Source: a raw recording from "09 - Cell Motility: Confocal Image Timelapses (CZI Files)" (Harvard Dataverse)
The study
Live cells in hydrogels (3D culture inferred) were imaged hourly in three conditions, Control, Stiff and CondMed (inferred: untreated, gel stiffening, conditioned medium), with three gels per condition, three fields per gel and four sessions. Species, cell type and gel composition are not stated.

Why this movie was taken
It is one routine recording of that set, made for cell tracking: Stiff, gel 2, field 1, first session. Both panels show the same 639 µm field (10x/0.30, 1.07 µm/pixel). Left, grey: constitutive red reporter, maximum projection of 27 planes (nominal step 5.67 µm). Right: the same signal in red over brightfield (middle plane only), used to track gel drift. 11 frames, 1 h apart, labelled hours 2-12; what hour 0 marks, and treatment timing and dose, are unknown. Depth is lost in the projection. Drift is uncorrected, so motion shared by the whole field is gel or stage drift; cells can brighten or fade by entering or leaving the imaged depth. The brightest parts saturate. Lack of red does not mean lack of reporter. Large round outlines in brightfield are unidentified.

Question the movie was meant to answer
Do individual cells move or change shape in this gel over these hours, beyond any shared drift?

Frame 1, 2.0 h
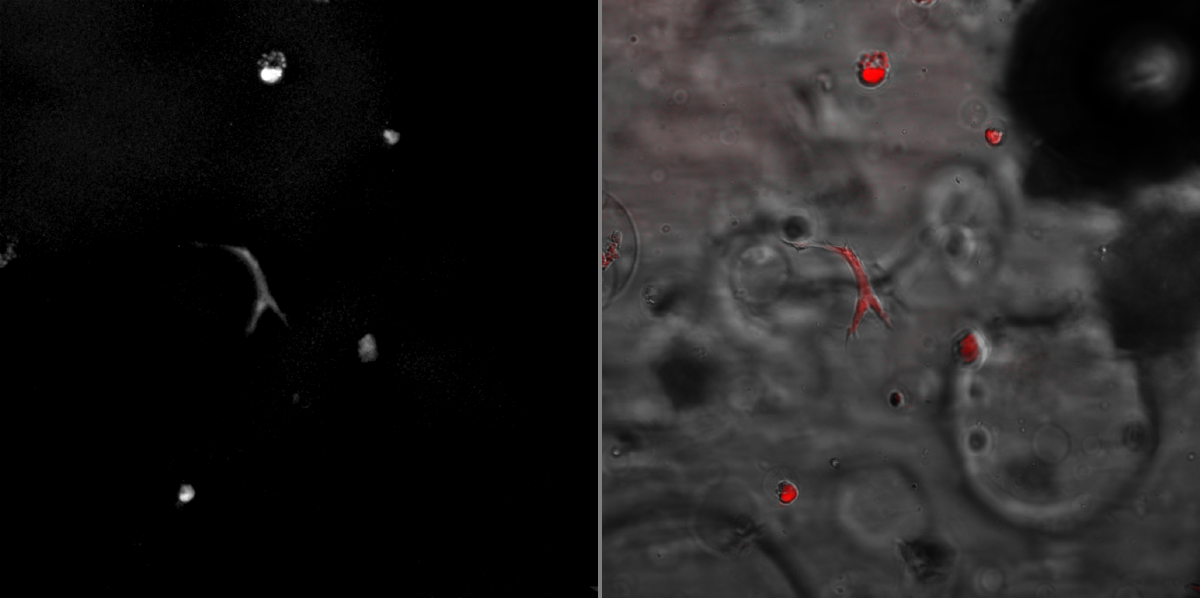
This is a sparse population of cells held in a hydrogel, probably in three dimensions, with a constitutive red reporter that outlines each cell body rather than reporting a change of state. In 3D gels generally, a cell spreads by pushing out actin-driven protrusions, gripping the matrix through adhesions and pulling with actomyosin. It advances only if it can squeeze through, deform or degrade the network. Stiffening, often achieved by denser crosslinking, can strengthen grip yet tighten confinement, so the movie asks whether individual cells move or remodel here beyond shared drift.

At 2 h the cells are in two contrasting states. One is already elongated and branched: a long, thin process leaves one end and the other forks in two, spanning well over 100 µm, so this part of the gel has allowed extensive spreading. Its polarity and any migration cannot be judged from one frame. Most other reporter-positive cells are compact and rounded without visible processes, which could mean confinement, poor adhesion, recent encapsulation or failing health. The brightest combines a saturated compact part with a granular cluster, and a speckled signal lies within a round outline at the field's edge. Both might be fragmenting or vesicle-filled cells, but neither shows that death is under way.

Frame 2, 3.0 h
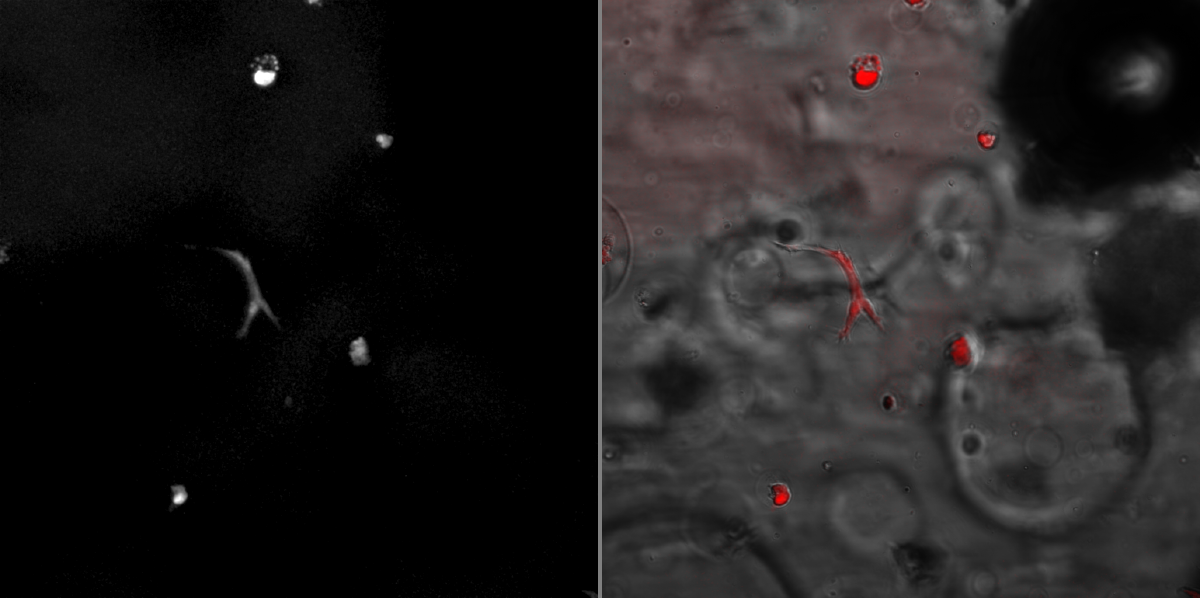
The cells largely hold their positions in the gel over this hour. The branched cell, the rounded cells and the unlabelled round outlines all shift together by roughly 6-9 µm, so this is gel or stage drift, not migration. The speckled object at the field's edge is partly carried out of view by the same shift, so its smaller signal does not mean that it is being lost.

The branched cell keeps its long process and two-pronged fork, with no clear net extension or retraction. One prong tip looks slightly more splayed, perhaps local actin-driven probing, but one frame cannot establish that. An arbor this stable suggests that adhesion and contractile tension are balanced against the matrix, though hourly sampling would miss brief protrusions.

The rounded cells stay compact. The one beside the large outline looks a little more lobed, possibly cortical blebbing or just a small rotation or focus change. Its reporter also brightens by more than half while the other cells gain at most about a sixth. With a constitutive reporter, that more probably means the cell now lies better within the imaged depth than that it makes more protein. The brightest object keeps its granular cluster beside the saturated part, so nothing yet shows progressive fragmentation.

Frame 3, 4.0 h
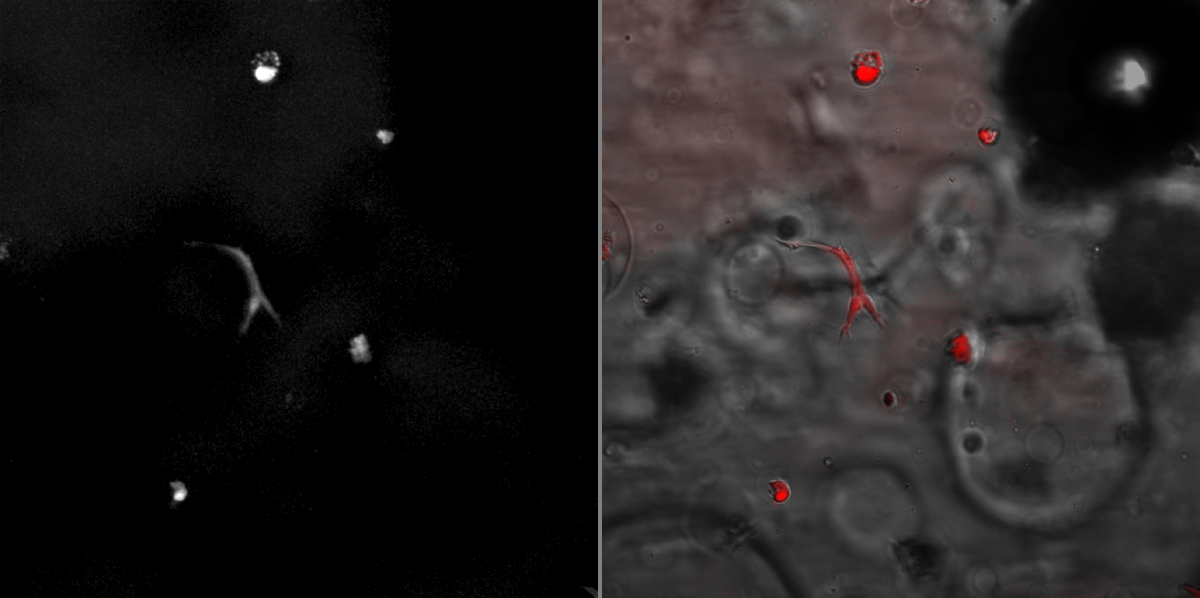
The cells still hold their places in the gel: reporter-positive cells and unlabelled outlines shift together by only about 3-4 µm. The direction has changed, though: the sideways part of the drift almost stops and the other part reverses, carrying every object partly back. A reversal shared by cells and gel features is drift, so no cell shows migration of its own.

The branched cell keeps its bend, long process and fork. The prong tip that looked splayed at 3 h is now narrower, so any probing there was brief or only a focus effect, and it produced no net advance. The long process is a little clearer toward its end, but its reach is about the same, which fits a process that stays anchored rather than one pulling the body forward.

The cell beside the large outline again looks lobed, with a more ragged edge. Persistence over two frames makes local cortical activity, such as blebbing or short protrusions, somewhat more plausible, though rotation remains possible. The brightest object keeps its granular cluster, with no clear progression toward fragmentation.

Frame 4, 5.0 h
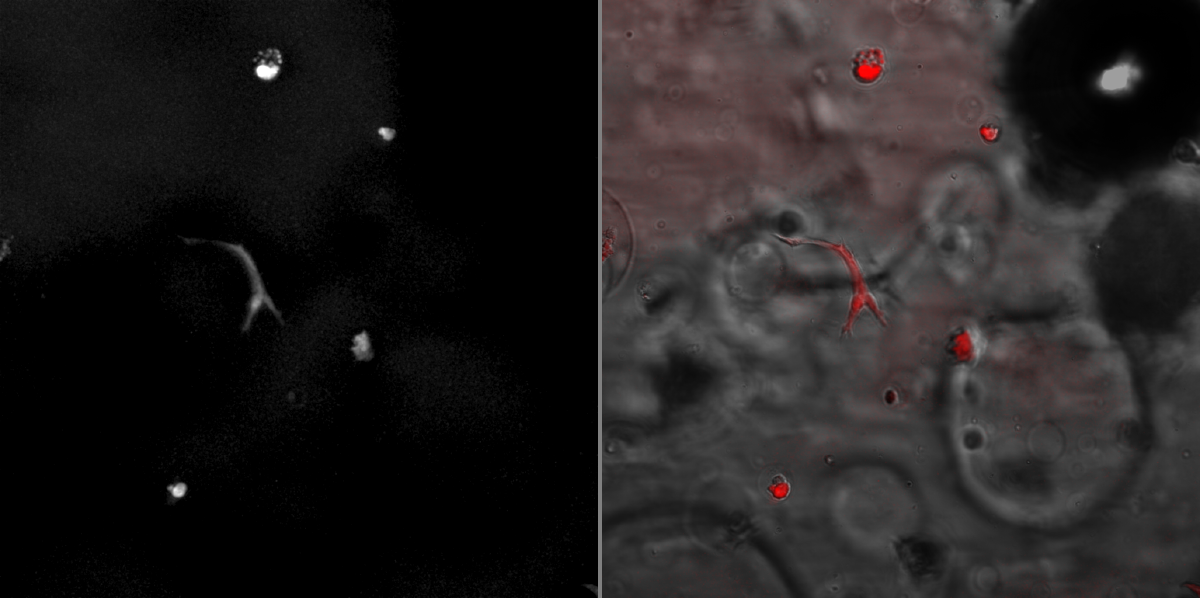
The spread cell still keeps its place in the gel: its bend and fork move only about 3-4 µm, much like most neighbours, so drift explains the displacement. Its prongs keep their length. The tip of the long process may reach a few micrometres farther, but it is faint, so this could be slight extension or better focus. Without forward movement of the body, it fits anchored, slowly adjusting protrusions.

The clearest individual change is in the rounded cell at the lower left, whose notched, crescent-like reporter signal is now more compact, with an unlabelled rounded bulge above it. It may be blebbing or rotating, and it sends out no long process. The cell beside the large outline remains ragged, so surface activity there is still possible but unproven.

The large dark bodies near one edge shift and change outline differently from the cells. They are unidentified, perhaps bubbles, but nearby cells show no obvious displacement in response.

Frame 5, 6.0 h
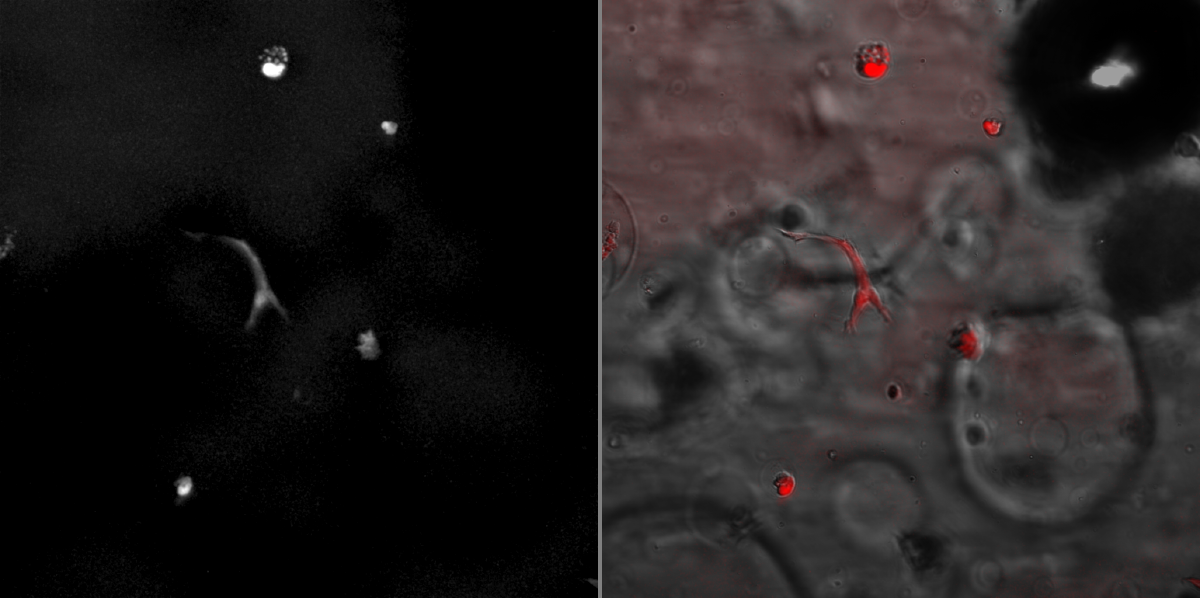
The cells remain in place in the gel for another hour. Reporter-positive cells and unlabelled outlines shift together by roughly 5-7 µm, and this carries more of the speckled object back into view at the field's edge, supporting the earlier reading that it was not being lost. The branched cell keeps its bend, fork and reach. The possible lengthening of its long process at 5 h has not continued, so it looks anchored rather than advancing.

The reporter has begun to slip sideways from the brightfield bodies, by a few micrometres in the brightest cell, the fork and the lower-left cell alike. In the cell beside the large outline, the reporter now lies toward one side of a dark, ragged body. Because the slip is shared, the one-sidedness is better explained by mismatch between the projected reporter and the single brightfield plane than by blebbing or swelling. That cell's reporter also falls by about a fifth while the others hold, which could mean it is leaving the imaged depth or starting to fail.

The lower-left cell's unlabelled bulge is less distinct and its reporter outline fuller and more oval, as if a bleb had refilled or retracted, though a turn of the cell would look the same. Neither cell extends a long process or moves independently.

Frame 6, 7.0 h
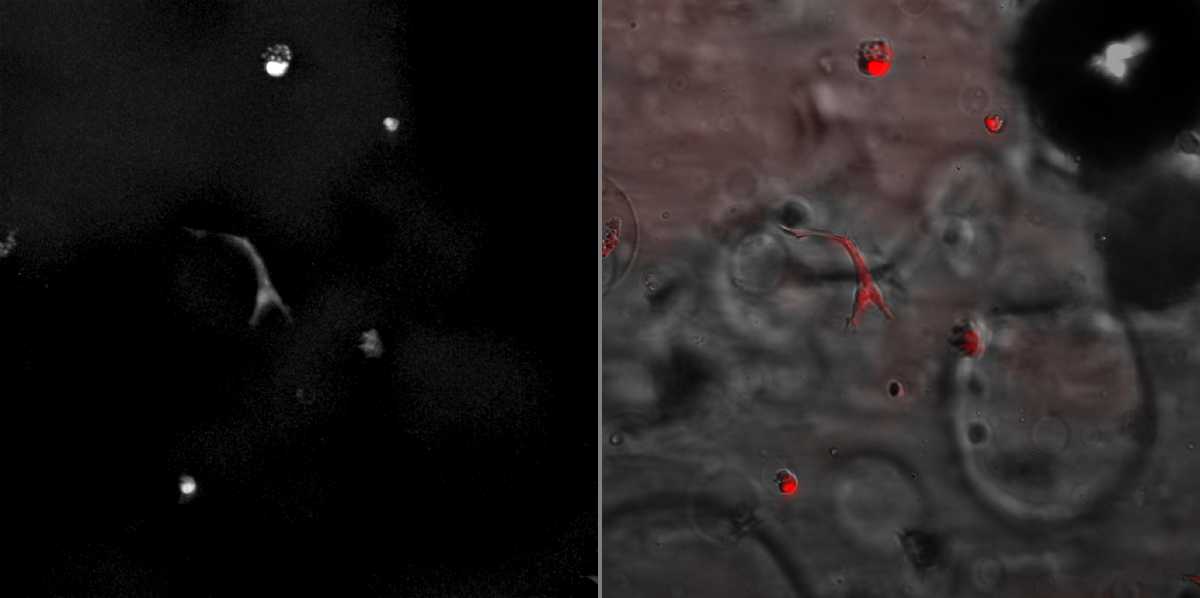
The cells stay anchored for another hour: the branched cell, compact cells and unlabelled outlines again shift together by about 2-4 µm, which is drift. The branched cell keeps its bend and overall reach. Its fork looks slightly fuller at the junction, while one prong's reporter signal thins near the tip. Cytoplasm may be shifting between protrusions, but a small tilt or focus change could look the same, and the body does not advance.

The lower-left cell's reporter loses its hooked upper edge and becomes a bright part with a dimmer cap, so its shape is still adjusting or the cell is turning slightly. The dark, reporter-poor flank beside it is not strong evidence of a bleb: the reporter now lies to the same side of its brightfield body in the brightest cell, the fork and the cell beside the large outline, as expected from an overlay mismatch that is growing.

The cell beside the large outline loses about a third of its reporter while its neighbours keep theirs. This is local to that cell rather than bleaching of the whole field, so departure from the imaged depth or declining health could each explain it.

The large dark bodies change outline again without visibly dragging nearby cells.

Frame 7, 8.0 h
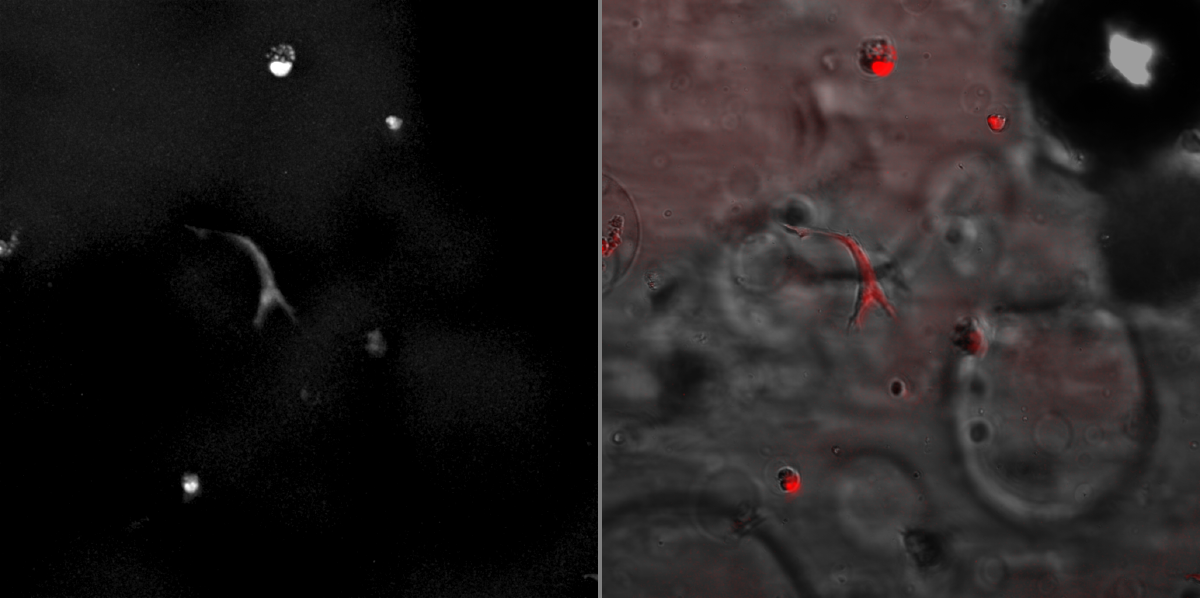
The branched cell still shows no movement of its own. Its fork, bend and long process shift together with the compact cells by roughly 3-4 µm, and their brightfield outlines move alike to within about half a micrometre. The cell is therefore not measurably stretching, and the fork is not pulling against the process. Both prongs' reporter lies beside rather than over their brightfield outlines, but the compact cells show the same offset in the same direction. It comes from comparing a projection with one brightfield plane, perhaps as the gel drifts in depth or tilts, and not from a moving prong.

The cell beside the large outline loses about half its remaining reporter in this hour, while its dark, granular body stays in place. Declining health becomes a little more plausible, but so does departure from the imaged depth, because its neighbours do not dim. The lower-left cell stays where it is; its body settles into a rounded, two-lobed outline, and its one-sided reporter is largely the shared offset.

The brightest cell and its granular cluster remain stable. The speckled object at the field's edge shows more and brighter grains, at least partly because drift has brought more of it into view.

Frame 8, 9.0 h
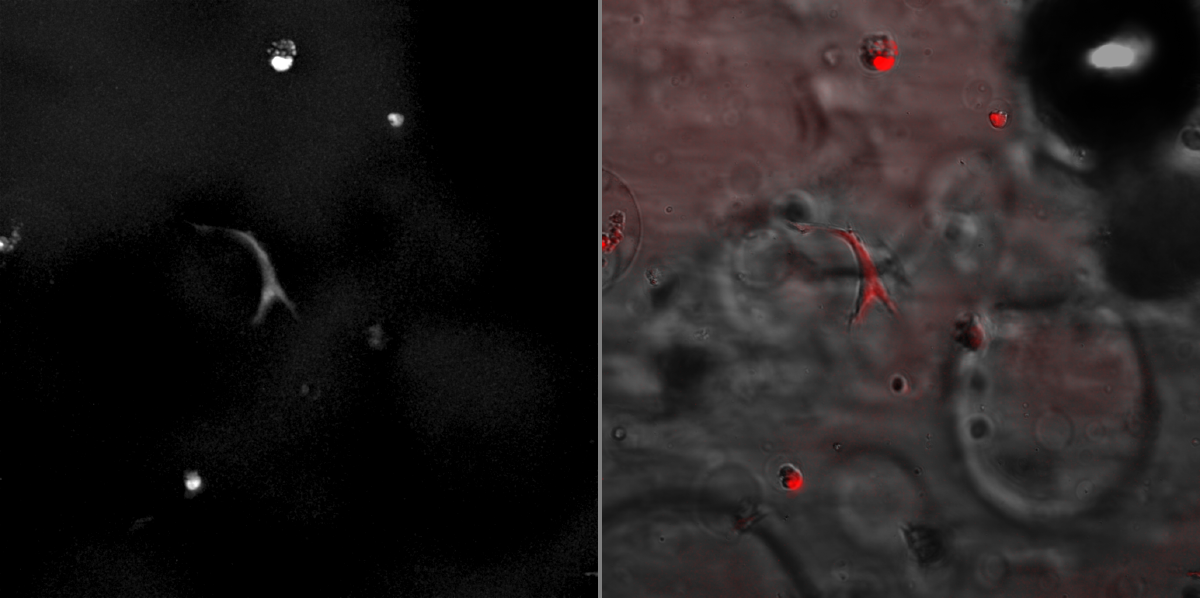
The branched cell stays spread and anchored. Its fork, bend and long process move with the compact cells and unlabelled outlines by roughly 3-5 µm, so drift accounts for the displacement. The prong's reporter still lies beside its brightfield outline, by about as much as an hour ago, and the compact cells share the offset, so it says nothing about pulling or probing. Adhesions probably hold the cell with little net remodelling.

The cell beside the large outline loses more than half its remaining reporter and looks more mottled, still on one side of a dark, granular body. Leakage from a failing cell remains possible, but so does departure from the imaged depth. The lower-left cell holds its two-lobed outline and sends out no process.

Near the lower-left cell, faint reporter signal is clearer over a dark, spindly outline that brightfield already showed. This may be a second spread cell, more likely entering the imaged depth than newly extending. If so, one cell is gaining signal while another loses it, which slow movement of the gel in depth could produce.

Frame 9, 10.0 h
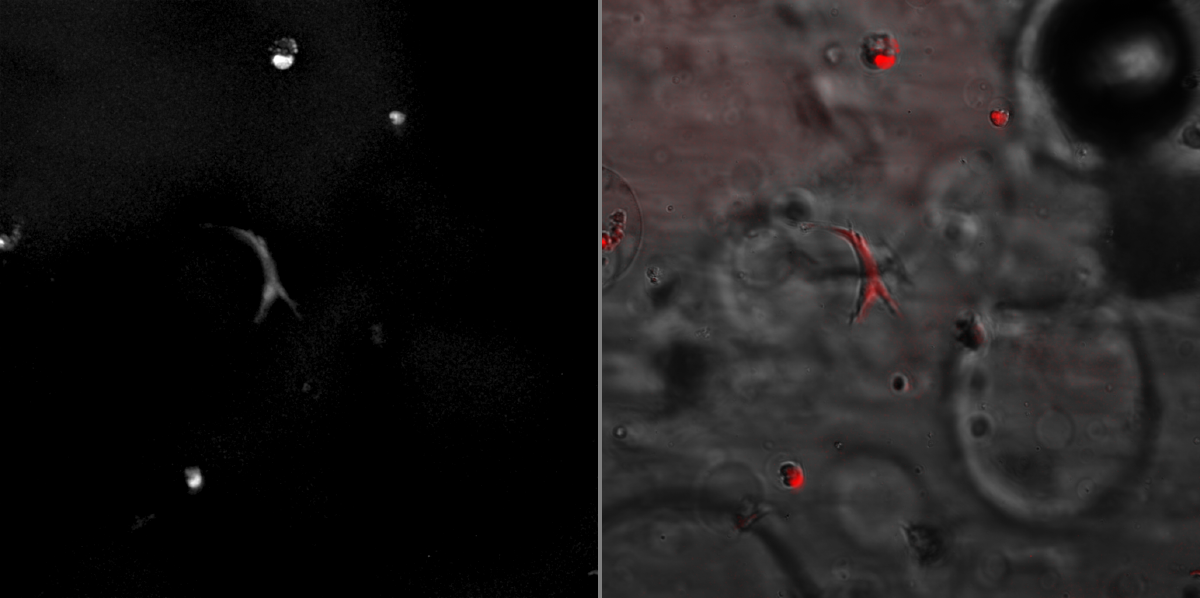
The spread cell stays anchored. The bend and fork shift only about 1-3 µm, like the compact cells, so drift explains that motion. The visible reporter in the long process ends roughly 10 µm nearer the body, but in brightfield the knot near its end has not been drawn toward the bend, and a faint strand still runs beyond it. Most cells and the background haze dim together this hour, so the faintest part of the cell has probably dropped below detection. Withdrawal, which would need local loss of adhesion and actomyosin contraction, is not supported.

The brightest cell changes more clearly. Its reporter falls by about a fifth and part of its compact core is no longer saturated, while its body and granules stay intact. Much of this could belong to the shared dimming. The cell beside the large outline loses most of its remaining reporter signal, more than that dimming explains, although its dark, ragged body stays in place and the small compact cell above remains bright. Leakage of reporter from a failing cell would fit, but so would departure from the imaged depth.

The lower-left cell and the possible second spread cell show no clear extension. The upper large dark body becomes rounder and smaller without visibly dragging nearby cells.

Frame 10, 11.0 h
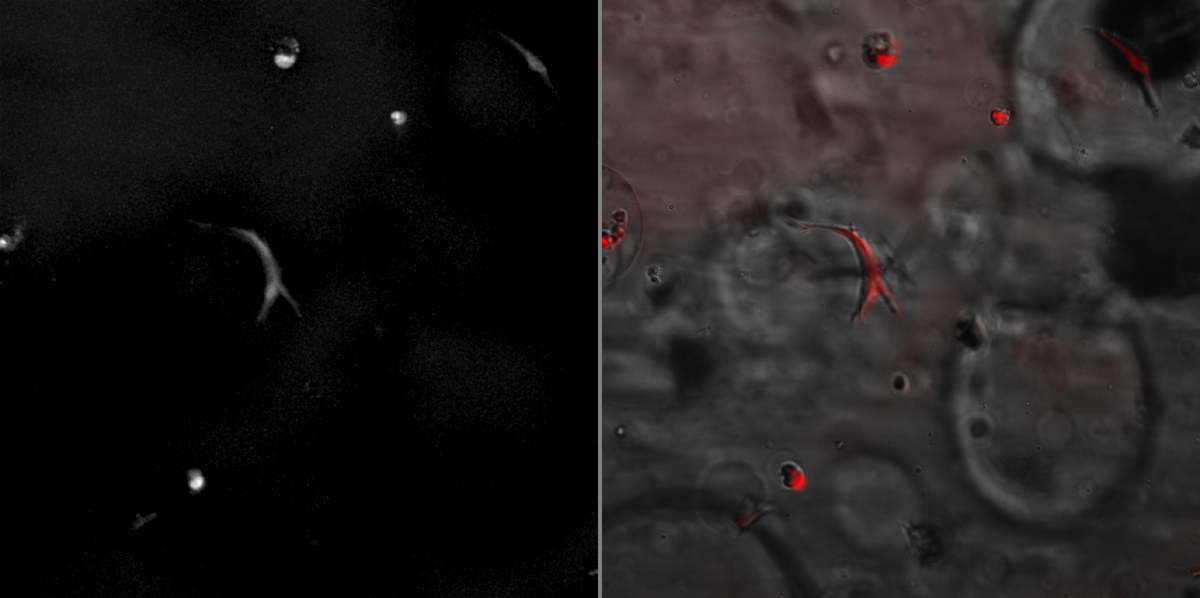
A second well-spread cell becomes visible near the upper edge, where the large dark body has partly cleared. Its reporter fills a tapered body for about 80 µm, and in brightfield the processes at both ends carry it to roughly 115 µm. It was probably already there, hidden by the dark body: the background haze also returns in this area, as expected if a bubble or similar object had been blocking light. Migration or spreading within one hour is less likely. Extensive spreading in this gel is therefore not unique to the branched cell.

The brightest cell loses over two fifths of its reporter this hour, in its core and grains alike, while the branched, lower-left and small compact cells hold or brighten slightly. Its granular body remains in brightfield without breaking up. A cell leaving the imaged depth or losing reporter could each look like this. The faint spindly cell near the lower-left compact cell becomes about three times brighter over an unchanged outline, so some cells may be entering the imaged depth as others leave it.

The branched cell's long process is visible again to about its earlier reach, consistent with dimming at 10 h. Its body and fork shift only about 2-3 µm with the compact cells, so it remains anchored. The cell beside the large outline has almost no detectable reporter, yet its dark body persists. Leakage from a dying cell remains plausible.

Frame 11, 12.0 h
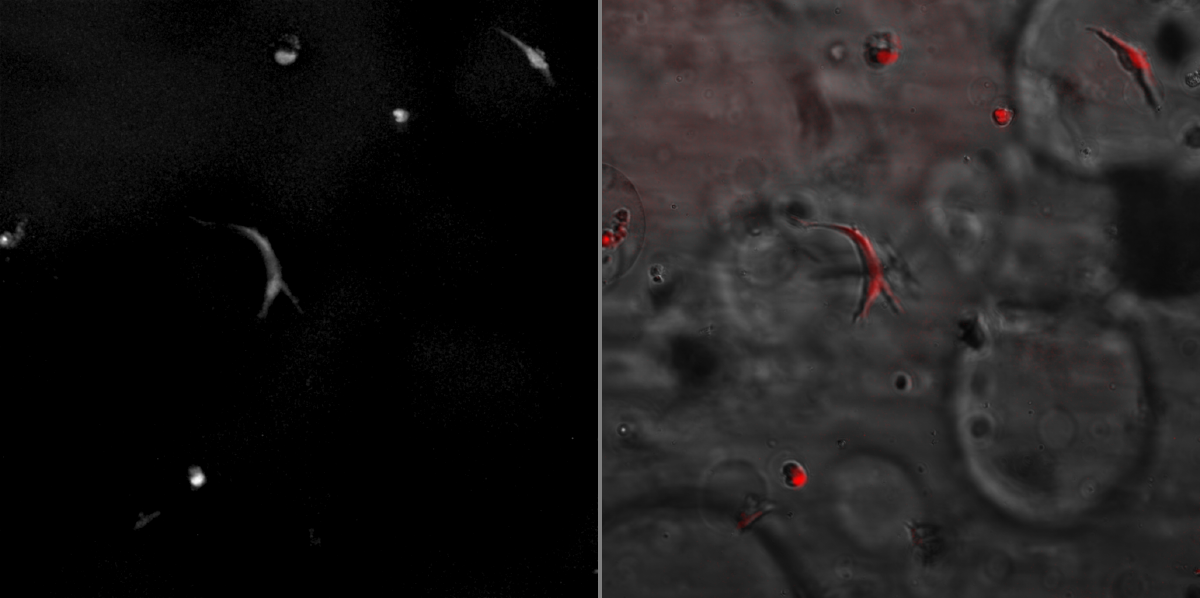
The spread cells stay anchored through the last hour. The second one keeps its place and tapered shape as the dark body beside it shrinks to a small remnant, and its reporter more than doubles, which supports the reading that it was uncovered rather than newly arrived. Its upper process shows a few micrometres farther, but better light could explain that. The branched cell keeps its bend, fork and long process, moving only about 2-4 µm with its compact neighbours.

The brightest cell fades further, losing about two fifths of its remaining reporter, so roughly a quarter of its 9 h signal is left. Its granular body persists without clear fragmentation, while the branched, lower-left and small compact cells dim only by about a tenth. A dark, ragged body low in the field, already present in brightfield, now shows clearer faint reporter; a change in depth or light is likelier than new expression. The cell beside the large outline has no detectable reporter. Cells fading and appearing side by side fit slow drift of the gel in depth, although death of the fading cells is not excluded.

Over these ten hours, no cell shows sustained migration beyond drift. Apart from the lower-left cell's early change, shape adjustments are small and ambiguous, consistent with strong anchorage or confinement, though this field alone cannot attribute that to stiffening.

